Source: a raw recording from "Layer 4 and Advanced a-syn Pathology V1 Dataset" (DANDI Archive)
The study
Alpha-synuclein preformed fibrils, which seed Lewy-like aggregates, were injected into mouse primary visual cortex (V1). Neuronal calcium was then imaged there in vivo, to follow layer 4 activity at 3-6 months and, in a different mouse line, activity at an advanced stage of pathology.

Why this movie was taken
It is one of many runs in that collection, not chosen for what it shows. A live Scnn1a-Cre:GCaMP8s mouse is filmed by two-photon microscopy in V1, 6 months after injection; the file does not say whether it got fibrils or was a control. The run is labelled DG, read as drifting gratings; stimulus times are not stored. GCaMP8s, targeted mainly to layer 4 excitatory neurons, brightens when they fire; it does not label aggregates. Left: fluorescence, fixed contrast. Right: same field, dF/F above each pixel's 30th percentile in the clip, 0% (black) to +81% (white); fine speckle is noise and embossed edges are tissue motion. The 150 frames span 0-59.6 s, about 0.4 s apart, each averaging four raw frames (10 Hz), so faster events are blurred. It is an excerpt (raw frames 484-1083 of 1500), rigidly aligned and smoothed, with no bleaching correction stated. Scale not recorded; orientation may be rotated or mirrored.

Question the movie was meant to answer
Which cells in this V1 field, if any, change in calcium signal during the visual stimulation run, when, and how are any changes distributed in space and time?

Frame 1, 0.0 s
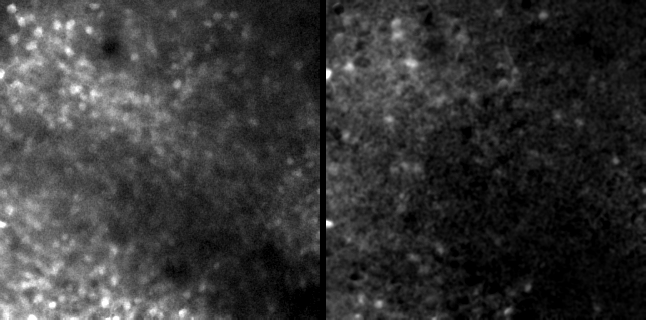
Layer 4 excitatory neurons of V1 are the main thalamic input stage of visual cortex: axons from the lateral geniculate drive them, they excite one another locally, and they pass the signal up to layer 2/3. When one fires, calcium enters through voltage-gated channels and GCaMP8s brightens within tens of milliseconds, then fades more slowly as calcium is cleared. Drifting gratings should therefore recruit scattered subsets of cells, because in mouse V1 neighbouring neurons often prefer different orientations. The wider study asks whether seeded alpha-synuclein aggregates alter this activity, but this animal's treatment is unknown and aggregates carry no label.

Many small, round somata are packed into two well-labelled patches, separated by dimmer tissue where fewer cell bodies stand out. That unevenness could reflect expression, depth across a tilted or curved layer, or shading by surface vessels; the compact dark spot beside the denser patch is probably a vessel. At this moment somatic activity is sparse. A handful of separate somata sit well above their own baselines, while the neuropil is weakly raised across the well-labelled side, most clearly around the upper patch, perhaps from many dendrites and axons active together or from out-of-focus cells. Most neurons are near baseline. Without stimulus times, evoked and spontaneous firing cannot be separated.

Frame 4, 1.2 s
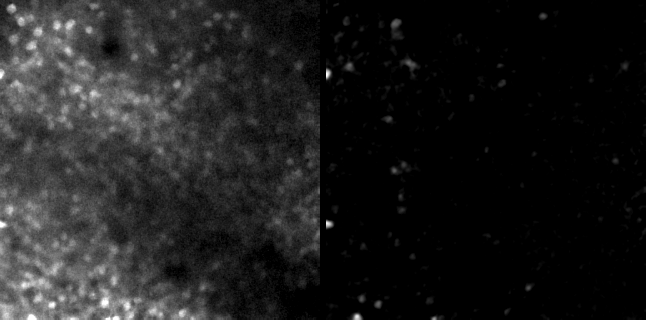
A shared wave of activity is dying away, leaving a few neurons active on their own. The diffuse neuropil signal falls steadily on both sides of the field and is almost at baseline by 1.2 s. This fall is probably the end of a brief population event, as calcium is cleared from many dendrites, axons and out-of-focus cells once their firing drops. Cell bodies stay in register and equally well resolved throughout, so a focus shift is unlikely to be the main cause.

The individual somata follow their own courses. Two cells at the edge of the field stay strongly raised, so they are probably still firing. At 0.4 s one soma in a small group between the patches brightens and then weakens, while another at the border of the lower patch turns on and stays raised. Such scattered activity fits cells with different inputs, but whether a grating ended or changed here is unknown.

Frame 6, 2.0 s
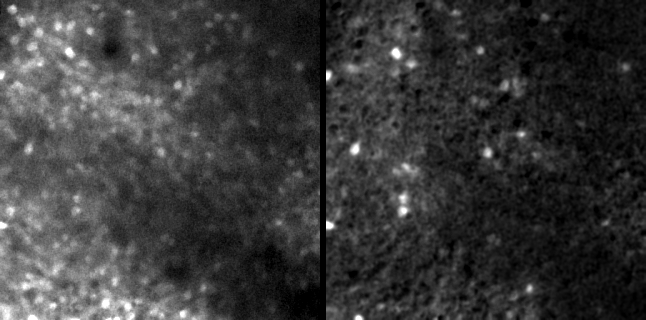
A second population event is starting, and this time we see it rise. The neuropil lifts faintly at 1.6 s, then much more by 2.0 s, most clearly on the densely labelled side. Several somata join within the same 0.4 s. One in the upper patch and another between the patches go from near baseline to among the brightest, while a third at the upper patch's border was already faintly raised at 1.6 s. A close pair between the patches builds over both steps, as expected if spikes keep adding calcium faster than it is cleared.

Sharp jumps in separate cells argue for real firing, although movement may contribute to the pitted background. Some small dark pits could be silent somata within active neuropil. Recruitment is selective: most cells stay low, and one active upper-patch cell has faded. Shared thalamic drive at a grating onset could explain this, as could spontaneous activity or arousal.

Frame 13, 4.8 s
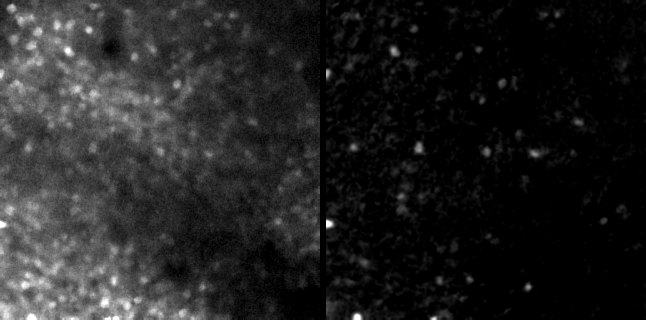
Activity passes from one small set of layer 4 neurons to another. The close pair between the patches peaks at about 2.0-2.4 s, then fades over more than a second, so its firing probably tapers off rather than stopping abruptly. A soma in the sparsely labelled far side of the field and one at the lower patch's border brighten at 2.4 s, then weaken. By 4.0 s another soma between the patches has switched on. It peaks at 4.4 s, as two lower-patch cells are also raised. One edge cell stays high throughout, suggesting sustained firing. Such turnover would fit differently tuned cells seeing successive gratings, or spontaneous activity.

The neuropil dims by 2.8 s, rises again by 3.6 s, then drops nearly everywhere between 4.4 and 4.8 s. The cell bodies stay in register and lose only about half as much contrast as the haze around them loses brightness, so a focus shift or uniform dimming fits poorly as the whole cause; reduced activity in shared neuropil is likelier. The staggered changes in single cells remain the clearest evidence of firing.

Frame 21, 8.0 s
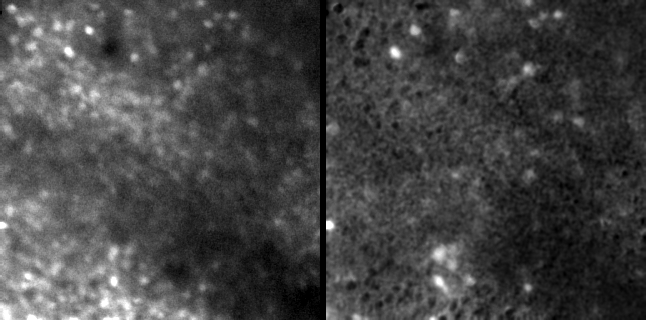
A new set of layer 4 neurons takes over and holds its activity for about two seconds. After the field's quietest moments at 5.2-5.6 s, a compact group at the lower patch's border is raised by 6.0 s. Its two brightest somata strengthen by 6.4-6.8 s and stay up, suggesting repeated spiking that keeps replenishing calcium. Far from them, a soma beyond the upper patch is also up by 6.0 s, and an upper-patch cell strengthens by 6.4 s. Meanwhile, cells between the patches fade by 6.8 s. Shared visual input could recruit these separated cells together; local excitation may help bind the close group, but spontaneous firing would look similar.

The diffuse signal also climbs, from 6.8 s to a broad peak at 8.0 s about a fifth brighter. Cell bodies blur slightly at that peak, so the tissue probably moved, perhaps because the mouse did, and blurring may deepen some of the dark pits over somata. Blur alone only spreads light, however, so it does not explain the field-wide rise; shared neuropil activity is the likelier source.

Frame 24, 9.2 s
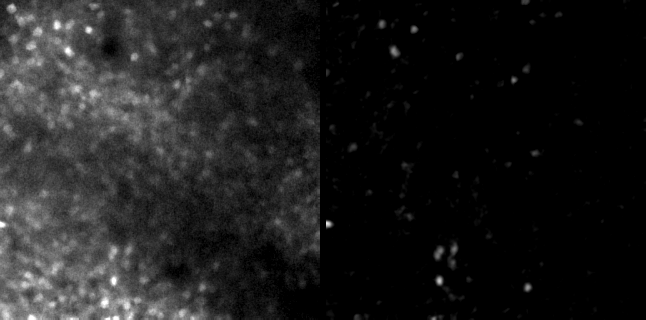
The lower-patch border group keeps firing while a few other layer 4 neurons join it. As the tissue settles and the smeared cell bodies sharpen, the group resolves by 8.8 s into at least four somata, all still raised at 9.2 s. Calcium held up this long suggests continued spiking, and shared input or local excitation remains possible. A soma in the sparse tissue beyond that patch, faint at 8.0 s, brightens at 8.4 s and stays up. An upper-patch soma becomes distinct then too, though refocusing may have helped reveal it. A cell between the patches peaks around 8.4-8.8 s and then weakens.

The neuropil remains raised at 8.4 s, when the smear is already easing, then falls through 8.8 s to near baseline by 9.2 s. A brief arousal or running bout could both shift the brain and excite V1. The cell bodies keep most of their contrast through the fall, which argues against a simple loss of brightness. The field's lows at about 1.2, 5.6 and 9.2 s are roughly 4 s apart, as neuropil paced by repeated gratings would be, but three lows do not yet make a rhythm.

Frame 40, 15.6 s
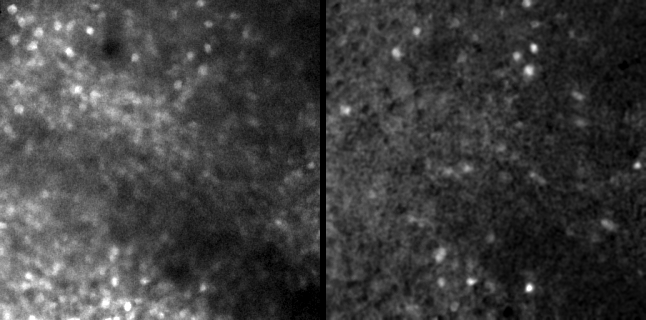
The long bout at the lower patch's border wanes and then partly revives, while layer 4 neurons beyond the upper patch become active. The border group stays strong through 11.2 s; its upper members weaken by 12.4 s and its brightest soma by 13.6 s, so spiking probably tapers at different times in each cell. One member instead strengthens from 13.6 s, and two upper members brighten again by 15.2 s. The long-active edge cell fades. Meanwhile an upper-patch soma stays high from 10.4 to 12.4 s, while another peaks at 11.2 s and fades over the next second. Beyond that patch, several somata rise by 11.2 s; two neighbours strengthen by 14.4 s and remain high, and a cell at the field's far edge switches on by 13.6 s. The soma in sparse tissue stays raised throughout. This handover fits changing visual drive to differently tuned cells, but also spontaneous firing.

The diffuse signal dips at 13.2 s, about 4 s after the last deep low, then builds to a broad lift at 15.6 s. Pits and streaks show slight tissue movement, but the cell bodies stay in register, so shared neuropil activity is the likelier source of the lift.

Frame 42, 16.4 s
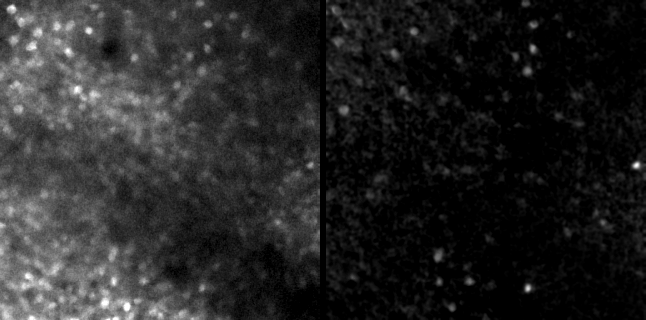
The layer 4 field returns toward quiet, leaving a few neurons firing on their own. The diffuse signal falls first in the sparsely labelled tissue, by 16.0 s, and lingers faintly on the densely labelled side before nearing baseline at 16.4 s. Calcium clearing from neuropil after a brief shared event would produce this. The streaked signals between the patches largely disappear too, so small movements contribute locally, but the cell bodies are equally well resolved before and after, which makes refocusing a weak explanation for the whole fall.

Against that fall, the cell at the field's far edge strengthens relative to its surroundings and the soma in sparse tissue remains clearly raised, so both are probably still spiking. The neighbours beyond the upper patch hold through 16.0 s, then dim together by 16.4 s, so their firing probably eases. At the lower patch's border, one soma stays compact and raised after the broad lift has gone, as expected if its revived firing is genuine.

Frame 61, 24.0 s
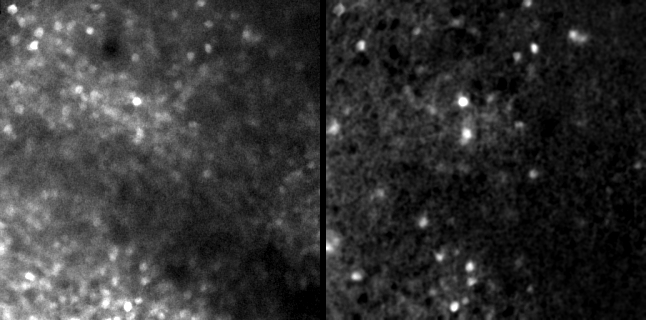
Layer 4 neurons of the lower patch become active together, and a few upper-patch cells strengthen as they do. Several lower-patch somata are raised by 18.8 s, and at least six are active at once around 22.4-23.2 s; one deep in the patch turns on at 21.2-22.0 s, while the rest of the field is low, so its spiking is a safe reading. Shared thalamic drive or local excitation could recruit them, but this does not show which. One upper-patch soma, weakly raised at 18.8 s, strengthens by 22.8 s and is among the brightest cells by 24.0 s. A second flares only at 24.0 s, beside a neighbour active since about 18 s. A haze near them persists at 21.6 s, when most other neuropil is near baseline, so it is probably genuine local dendritic and axonal activity.

Elsewhere, a cell or close pair beyond the upper patch is on by 18.8 s and stays up, while a soma between the patches joins by 22.8 s. One at the upper patch's margin peaks around 18.8-20.0 s, then weakens; the far-edge cell fades after 20.0 s. The main field-wide lows, at 17.6 and about 21.2 s, are again roughly 4 s apart, with a smaller dip between them.

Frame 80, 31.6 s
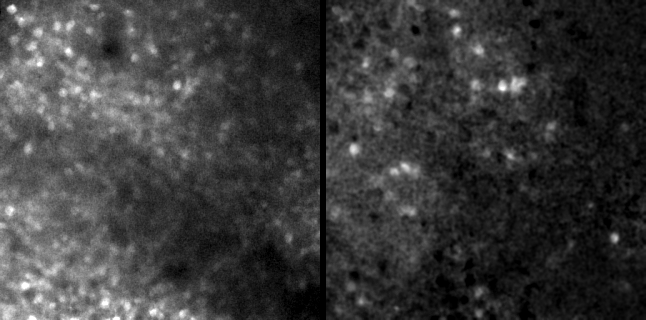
Activity turns over twice among separate layer 4 neurons. The two bright upper-patch somata weaken by 26.4 s and have largely faded by 28.0 s, probably as their spiking wanes and calcium is cleared. A cell at the field's edge beside that patch is on by 25.2 s, becomes the brightest in view and is still raised at 28.0 s, while somata in the sparse tissue join by 26.0-26.4 s and another upper-patch soma by 28.0 s.

The neuropil is high from 24.4 to 28.0 s, apart from dips near 25.6 and 26.4-26.8 s, then falls below baseline almost everywhere by 29.2 s and remains low at 30.4 s. Cell bodies lose only about a third as much contrast as the haze loses brightness, so the fall looks more like quiet neuropil than dimming of the whole image. Two somata near the presumed vessel already stand out weakly at 30.4 s, suggesting they were firing before the diffuse signal recovered.

By 31.2 s a close cluster at the upper patch's margin is active, and by 31.6 s a small group between the patches. Shared input or local excitation could recruit each group, but a link to the gratings cannot be tested.

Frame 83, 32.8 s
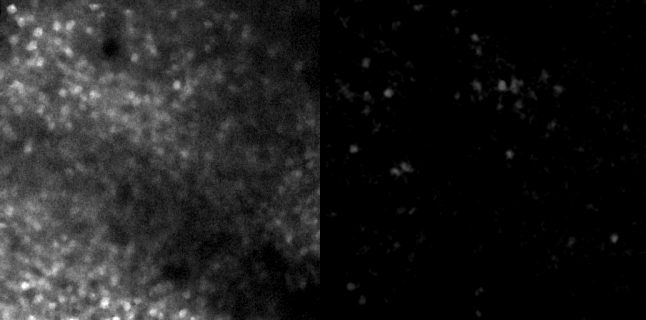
The layer 4 field quietens as a whole, while the neurons already active stay above their surroundings and no new group takes over. The diffuse signal falls at every step, reaching baseline first in the sparsely labelled tissue by 32.0 s, lingering on the densely labelled side at 32.4 s and dropping out by 32.8 s. Calcium clearing from dendrites and axons after shared firing could take about this long. The resting cell bodies keep nearly all their contrast and the regions fall at different times, so neither refocusing nor uniform dimming explains the drop well.

The upper-patch margin cluster and the group between the patches both weaken but remain visible, so their firing need not have stopped. One upper-patch soma stays bright through 32.4 s as its neighbours fade, and another emerges near the cluster then. Rising against the shared drop suggests brief spiking in the second cell, though it is weak again by 32.8 s. These outlasting signals fit cell-specific drive, evoked or spontaneous.

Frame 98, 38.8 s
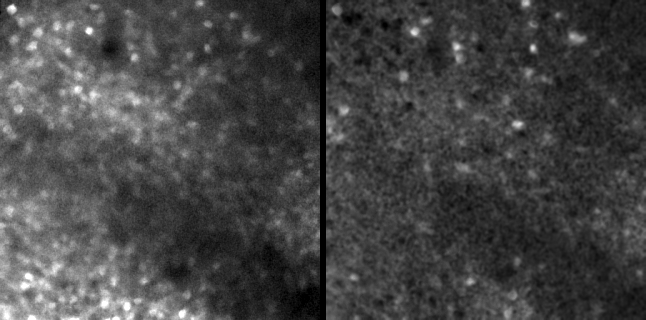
Two more rounds of shared signal pass through the layer 4 field, while a few neurons keep firing across the dip between them. By 33.6 s nearly everything has fallen to baseline except traces of the upper-patch margin cluster. At 34.8 s two upper-patch somata are newly bright; they weaken by 36.0 s, and only one is still raised at 38.8 s. A close pair beside the presumed vessel and a soma beyond it stay visible even when the field dips at 37.2-37.6 s, suggesting sustained spiking. A cell across the vessel and another at the upper patch's margin then turn on by 38.8 s, and a faint signal beyond the upper patch strengthens.

Most deep field-wide lows so far, near 1.2, 5.6, 9.2, 13.2, 17.6, 21.2, 29.2, 33.6 and 37.4 s, fall close to a 4 s beat; the one expected near 25 s is shallow. Repeated grating-driven neuropil activity could produce this rhythm, though the missing stimulus times leave that a guess. The lift scales with how strongly each region is labelled, being weakest in the dimmest tissue, which argues against simple stray light from a screen.

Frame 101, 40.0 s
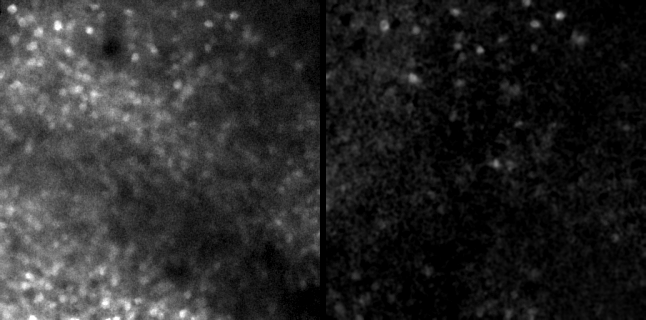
Activity passes to a new set of layer 4 neurons as the shared signal subsides. The neuropil eases by 39.2 s, drops sharply by 39.6 s in the sparse tissue, and lingers faintly around the upper patch at 40.0 s. Calcium clearing after a brief shared event would produce this, and the cell bodies stay sharp and in register, so a focus shift is not needed to explain it.

Several somata move against the fall, so their spiking is the safest reading. A cell between the patches turns on at 39.2 s and stays up; one near the field's edge beyond the vessel strengthens to become among the brightest. An upper-patch soma sharpens from 39.6 s, and another in that patch joins at 40.0 s. Meanwhile, the pair beside the vessel and the bright soma at the upper patch's margin fade, probably as their firing wanes.

At 40.0 s the diffuse signal is still clearly above its level at 37.6 s, so this is a partial decline rather than another deep low, and it does not break the 4 s spacing.

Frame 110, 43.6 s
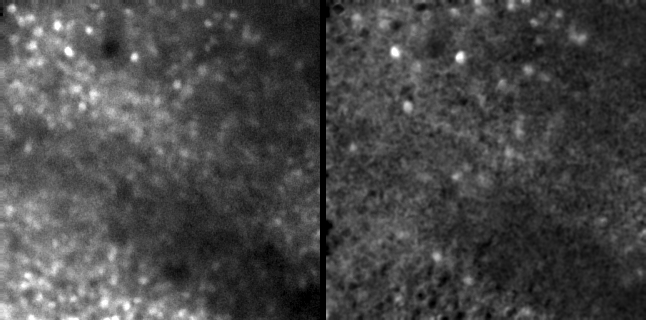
A new pair of upper-patch neurons, one on each side of the presumed vessel, fires strongly as the previous set fades. Both stand out by 41.6 s, remain bright when the field dips at 42.4 s, and are brighter at 43.2 s. Holding steady against a falling background points to repeated spiking that adds calcium faster than it is cleared. A third upper-patch soma, near baseline at 42.4 s, is bright by 43.2 s and eases slightly by 43.6 s, while the upper-patch cell active at 40.0 s fades by then.

Between the patches, a small group strengthens at 40.8 s and wanes after 41.6 s; a separate soma there peaks near 42.0 s, then weakens. Similar onset in the vessel-flanking pair fits shared drive, but coincidence is possible.

The diffuse signal is low at 40.8-41.2 s, about 4 s after the previous deep low, so the beat continues; the second dip at 42.4 s shows that other fluctuations ride on it. The lift at 43.6 s comes with slight blurring, which may deepen the dark pits in the lower patch but cannot by itself brighten the whole field.

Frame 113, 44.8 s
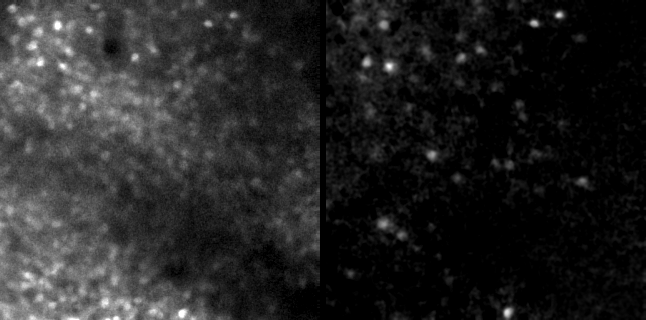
Firing turns over almost completely as the shared signal collapses, leaving a sparse, widely scattered set of layer 4 neurons active. The strong vessel-flanking pair does not fade in step: one cell is still raised at 44.0 s and then loses nearly all its signal by 44.4 s, while the other declines more gradually and is still weakly raised at 44.8 s. Their similar onsets therefore need not mean a common drive throughout.

Two other upper-patch somata and one at the lower patch's edge are bright by 44.0 s, and two neighbours beyond the vessel strengthen together by 44.4 s. A further upper-patch soma and one between the patches stand out only at 44.8 s. Rising against the fall, these last two are probably spiking. In a small group near the lower patch, the strongest signal shifts from one cell to its neighbour, favouring individual firing over a common brightness change.

The neuropil drops first in the sparse tissue and is near baseline almost everywhere by 44.8 s. Calcium clearance fits this order; slight blurring at 44.0-44.4 s probably deepens the dark pits over cell bodies, but does not account for the field-wide fall.

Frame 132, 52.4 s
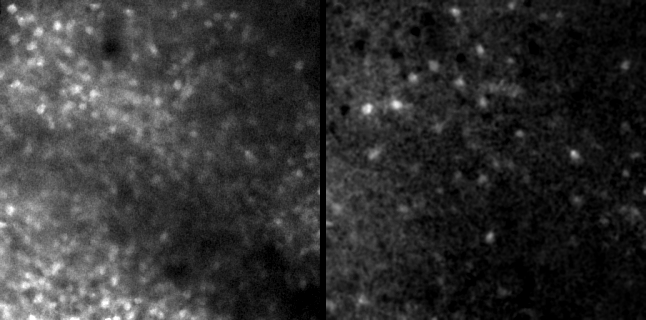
Firing passes through three overlapping sets of layer 4 neurons. The two brightest upper-patch somata at 44.8 s lose their lead as several patch neighbours rise by 46.0 s, and a close pair there stands out at 47.2 s even as the shared signal collapses. One soma of that pair and another patch cell stay raised through the low at 48.8-49.2 s, suggesting continued spiking. Across the vessel, a soma builds from about 48.0 s, peaks at 49.6 s while the field is at its lowest, stays strong to 51.6 s and has lost more than half its signal by 52.4 s; rising through the low makes its spiking especially clear. A small group at the sparse side's edge is active at 50.0-51.2 s. Two somata low in the upper patch are brightest at 52.4 s, with a cell in the sparse tissue and one between the patches.

The diffuse signal revives briefly at 48.0-48.4 s on the densely labelled side, falls again by 49.2 s, then climbs unevenly to a peak at 52.0 s and eases by 52.4 s. Compact dark pits then fall on cell bodies that remain sharp, so silent somata within active neuropil explain them well here, though a small focus shift remains possible.

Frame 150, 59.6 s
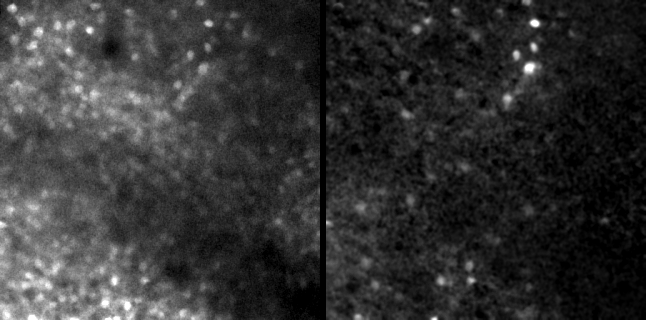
Firing gathers into a row of layer 4 neurons beyond the upper patch as other cells finish. The two bright patch somata from 52.4 s have faded by 54.8 s, when a sparse-tissue cell, already rising at 53.6 s, flares; it weakens through 57.2 s and is nearly gone by 59.6 s, suggesting a spike burst followed by calcium clearance. A margin cluster fades after 56.0 s. One soma in the row is up by 56.0 s, two more by 57.2 s, and all outlast the dip at 58.4 s. By 59.6 s the row has at least five active somata, two very bright, so shared input or local excitation is plausible; so is coincidence. Three lower-patch cells also remain active.

The diffuse signal falls everywhere by 53.2 s; the sparse tissue then recovers first, by 53.6 s, while the densely labelled patches stay low. The dip at 58.4 s is again somewhat deeper in the dense patches. Different timing across regions, with somata still sharp, fits changing neuropil activity better than uniform brightness loss. Across this excerpt, small changing sets of neurons fire over a diffuse signal that pulses about every 4 s. Gratings may pace it, but without stimulus times neither their drive nor pathology can be established.

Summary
Layer 4 excitatory neurons receive thalamic input, excite one another and pass activity to layer 2/3; GCaMP8s reports the calcium that enters as they spike. In this field, small, scattered sets of neurons took turns being active while most stayed near baseline. A few cells and the neuropil were raised at 0 s. A group at the lower patch's border was active from about 6 s, weakened between 11 and 14 s and partly revived by 15 s, while cells beyond the upper patch became active. At least six lower-patch neurons were active together near 22.4-23.2 s. Two upper-patch neurons led at 24.0 s and had largely faded by 28.0 s. Other sets followed, including a vessel-flanking pair at 41.6-43.6 s that faded at unequal rates. At 59.6 s, at least five neurons beyond the upper patch were active together. Beneath them, the diffuse signal pulsed across the field about every 4 s, with smaller fluctuations added. Resting cell bodies brightened much less than the haze around them, so shared neuropil activity is the likeliest main source, with small contributions from motion or focus possible.

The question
Partly answered. Individual neurons clearly change, and the movie shows when and where: sparse somata in both patches, between them, beyond the upper patch and occasionally in the sparse tissue. The strongest evidence is cells that rise or persist against a falling background, as at 21.2-22.0, 39.2-40.0, 42.4, 48.8-49.6 and 58.4 s. Frames at 8.0, 24.0, 40.0 and 59.6 s show largely different leading cells, sometimes clustered locally. The diffuse signal changes nearly everywhere, with a regular 4.0 s component carrying about 29% of its faster variation. Three other recordings, two from this mouse and one from another, pulse at the same 4.0 s, which suggests an external pace such as the grating cycle. Stimulus times are missing, so that remains an inference, and turnover of the active cells was not clearly locked to the beat here. With treatment unknown, the movie says nothing about pathology.

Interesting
First, neighbours sometimes fire together: the lower-border group for several seconds, the lower-patch set near 23 s, and the row at 59.6 s. Some row members are active earlier in other combinations (8.0, 24.0 s), which suggests flexible recruitment rather than a fixed ensemble. Co-activity is clear, its cause is not. Motion-corrected pairwise correlations across the whole run, compared with shuffled data and aligned to stimuli, would test this.

Second, the 4 s pulse is steadier than the firing of single cells. In layer 2/3 of mouse V1, neuropil responds to moving gratings more reliably than neighbouring somata [PMC5519560], and the same may hold here. The lift scales with labelling, which argues against added screen light, and scales poorly with somatic contrast, which argues against simple brightness changes. Stimulus times, running and pupil size, with a calcium-independent red fluorophore, would separate visual drive from arousal and residual artefact.

Third, dark pits on cell bodies during diffuse rises could be silent somata within active neuropil. This is likeliest at 52.0-52.4 s, when somata stayed sharp, but weaker at 8.0 and 43.6 s, when the tissue blurred. Segmented somatic and surrounding traces, with axial-motion correction, would decide.

